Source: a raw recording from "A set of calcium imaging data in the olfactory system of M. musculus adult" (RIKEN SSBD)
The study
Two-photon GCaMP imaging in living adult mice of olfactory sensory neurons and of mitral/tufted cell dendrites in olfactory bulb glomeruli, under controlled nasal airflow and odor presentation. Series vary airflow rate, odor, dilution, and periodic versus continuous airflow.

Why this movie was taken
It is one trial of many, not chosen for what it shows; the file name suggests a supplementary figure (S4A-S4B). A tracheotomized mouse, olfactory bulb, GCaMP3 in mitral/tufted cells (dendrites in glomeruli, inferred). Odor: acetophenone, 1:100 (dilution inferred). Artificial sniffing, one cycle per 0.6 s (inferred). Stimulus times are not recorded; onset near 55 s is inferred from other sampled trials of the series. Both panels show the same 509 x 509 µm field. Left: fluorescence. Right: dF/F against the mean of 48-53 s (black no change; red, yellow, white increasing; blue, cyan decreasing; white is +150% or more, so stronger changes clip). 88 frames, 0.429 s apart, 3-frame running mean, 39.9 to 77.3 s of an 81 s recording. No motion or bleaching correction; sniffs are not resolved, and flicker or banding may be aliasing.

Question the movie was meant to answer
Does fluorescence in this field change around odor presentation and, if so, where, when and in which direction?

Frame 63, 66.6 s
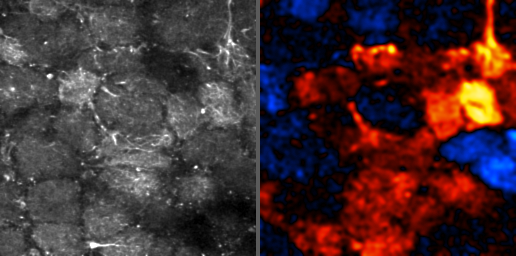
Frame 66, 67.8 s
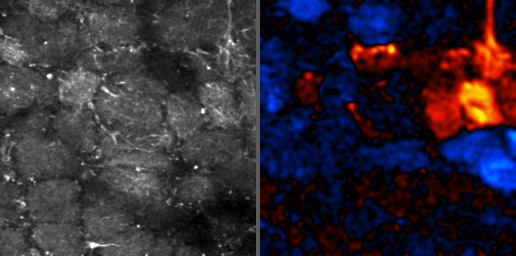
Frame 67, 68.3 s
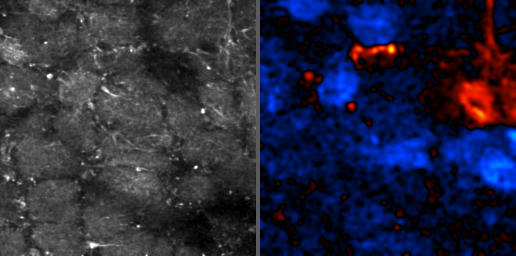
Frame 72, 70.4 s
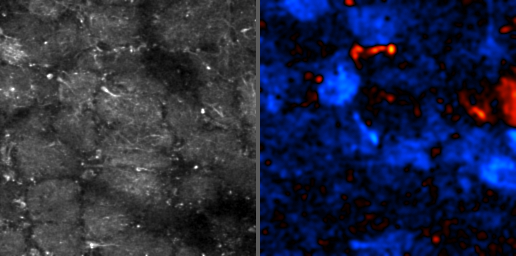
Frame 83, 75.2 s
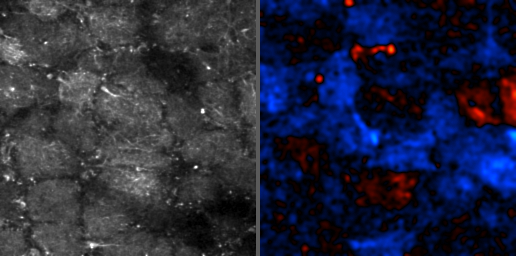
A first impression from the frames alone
The two suppressed territories separate at odor offset: the later one loses its distinct suppression while the earlier one stays deep. Seen: at 67.8 s both form one sharply outlined low region. By 68.3-68.7 s the larger, later territory becomes shallower and blends into the mildly low surround, while the rounded earlier one remains clearly low to the end. The notes treat them together. Inference: suppression of the second may be maintained by odor-driven activity next door and lift when it ends, while the first reflects a longer-lasting loss of input or resting activity. This would mean two mechanisms in adjacent territories. Part of the blending comes from the surround falling too.

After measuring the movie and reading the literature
Dimmed patch blends in as its surroundings dim
When the smell apparently ends, one of two neighbouring dimmed patches in the mouse smell centre stops standing out because everything around it dims, while its own measured brightness shows no clear jump; stray light could still hide one, and this is a single recording.

Stated first: this is one trial with one pair of territories. No repeat, varied odor duration, raw unaveraged data or receptor block was available, so any mechanism is untested.

Seen. During acetophenone, two touching territories, probably glomeruli, first brighten and then fall below rest. The rounded one (A) peaks at +40%, crosses zero at 57.9 s and settles near -25%; the upper one (B) peaks at +18%, crosses at 60.5 s and settles near -16%. Just after the inferred odor end (67.4-68.2 s) B loses its outline and A does not. Among 8 low patches, B alone loses over half its contrast.

That change is mostly not in B's measured signal. B moved from -16.2% to -15.1%, while its ring fell from +0.3% to -9.2%. B's step is within chance in 9 of 9 window choices, and four outlines and the gray panel agree. The same measure readily finds the central glomerulus's fall. None of the 8 patches steps up beyond chance. A colour scale that is black at zero makes a ring's fall look like a patch's disappearance; three-frame averaging cannot account for it.

Against this reading. Stray light from falling neighbours could hide a rise. Four dark patches fall by 0.46-0.89 of their rings' drop, an upper bound on leakage that is not small. Subtracting 10-20% of the ring's light gives B a step around the chance limit; 50% gives +11.4 to +22.3%, beyond it, with A at 0.0 to +3.2%. B minus A exceeds chance in 3 of 9 windows. A fitted bend puts B's recovery at 67.4 s (64.0-70.5) and A's at 73.5 s (71.7-73.9), and this order survives five fit starts, though B's bend leans on a brief dip and B has not risen above its earlier level before about 70.8 s. A is therefore not low to the end, and a difference in recovery time is plausible.

Inferred. The contrast account is the likeliest (about 60%); a hidden release of B stays open (about 30%). Nothing here separates lateral inhibition from reduced input. B's suppression lags its neighbour's activation by about four seconds and shows no measured jump when the neighbour falls. Odor-inhibited glomeruli beside active ones are known (PMC3578271), and suppression is mostly mirrored in excitatory input in PMC8059884. What could be new is only the recovery-time difference in this one pair. The record has no text on it and the likely source paper could not be opened.

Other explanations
1. B really rises at odor end, masked by stray light from falling neighbours (about 30%). For: at c=0.1-0.2 the hidden step is +3.1 to +8.1% (null maxima 5.5-6.0); at c=0.5 it is +11.4 to +22.3% (7.5-7.6). Dark patches drop by 0.46-0.89 of their rings; this is an upper bound, because such patches may hold real signal and blur. Against: the step exists only after subtraction, c for B is unknown, the wide ring includes the strongest responder, and wide-ring c=0.5 makes A step up as well (+3.2, maximum 3.1).

2. A and B recover at different times by one mechanism (compatible with the main explanation; about 50% that the difference is real). For: hinge intervals do not overlap. Against: n=1 pair; the B fit leans on a brief dip.

3. Lateral inhibition of B lifting with its neighbour, against input loss in A (the reader's reading; about 8%). For: B abuts the strongest glomerulus, and rival 1 would suit it. Against: no measured step in B as the neighbour falls from about +80% to +11%; B crosses zero only at 60.5 s although the neighbour is bright from 56 s. No test of mechanism exists here.

4. Motion or clipping: rejected. Shift at most 0.1 px; A and B values are -36.9 to +51.4%, within the scale, with no saturated gray pixels.

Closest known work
Nearest opened: PMC3578271 (Homma 2013; passages): odor-INHIBITED glomeruli and juxtaglomerular neurons by two-photon calcium imaging, and separate OFF responses whose latency follows odor duration; inhibited signals are placed postsynaptically, the circuit left open. Same: glomeruli darkening with odor beside active ones. Differs: 2-s pulses, synthetic dyes, no comparison of two adjacent suppressed glomeruli at offset in the passages read. Left as possibly new: only the unreplicated difference in recovery time between two neighbouring suppressed territories.

PMC8059884 (opened): suppressive and biphasic responses, mitral/tufted suppression nearly always mirrored in glutamate input. Differs: suppression measured only to 500 ms after offset.

PMC11908152 (opened): suppression in subsets of mitral/tufted glomeruli grows with excitation. Differs: concentration, not offset.

PMC4585128 (opened): responses reduced for minutes after 30 s odor, attributed to receptor-neuron adaptation. Differs: tests responses, not resting level.

PMC13116878 (opened): resting glomerular activity, partly airflow-driven, allows graded decreases. Differs: basal map in awake mice.

PMC3610170 (opened), PMC7335155 and PMC4672005: no match to this pattern in the passages read.

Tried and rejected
Abrupt rise of B in the uncorrected signal: 0 of 9 windows exceed null; four masks and the gray panel agree. Sub-regions: B_right +3.0 (null maximum 3.5) is the strongest in dF/F; one 5-px spot explains B's small mean step. Step scan: B's largest value, +4.4, comes at 70.8 s, about three seconds after offset, and is above the pre-odor maximum of 3.7, which agrees with a later gradual rise. Sniff aliasing in B: pre-odor spectrum peaks at 5.0, 2.1 and 2.5 s, no clear 1.5 s alias. Stray-light correction: outcome depends on an unknown fraction. Note: the dF/F nulls in a check included one late window; a check uses pre-odor windows only (A's maximum then 1.9, equal to its own fall of 1.9; B's unchanged). Processing: the 3-frame running mean spreads a step over about 0.9 s and cannot abolish one; the colour scale, turning black at zero, and the missing detector-offset subtraction shape the visible outline; the excerpt ends at 77.3 s, during recovery.

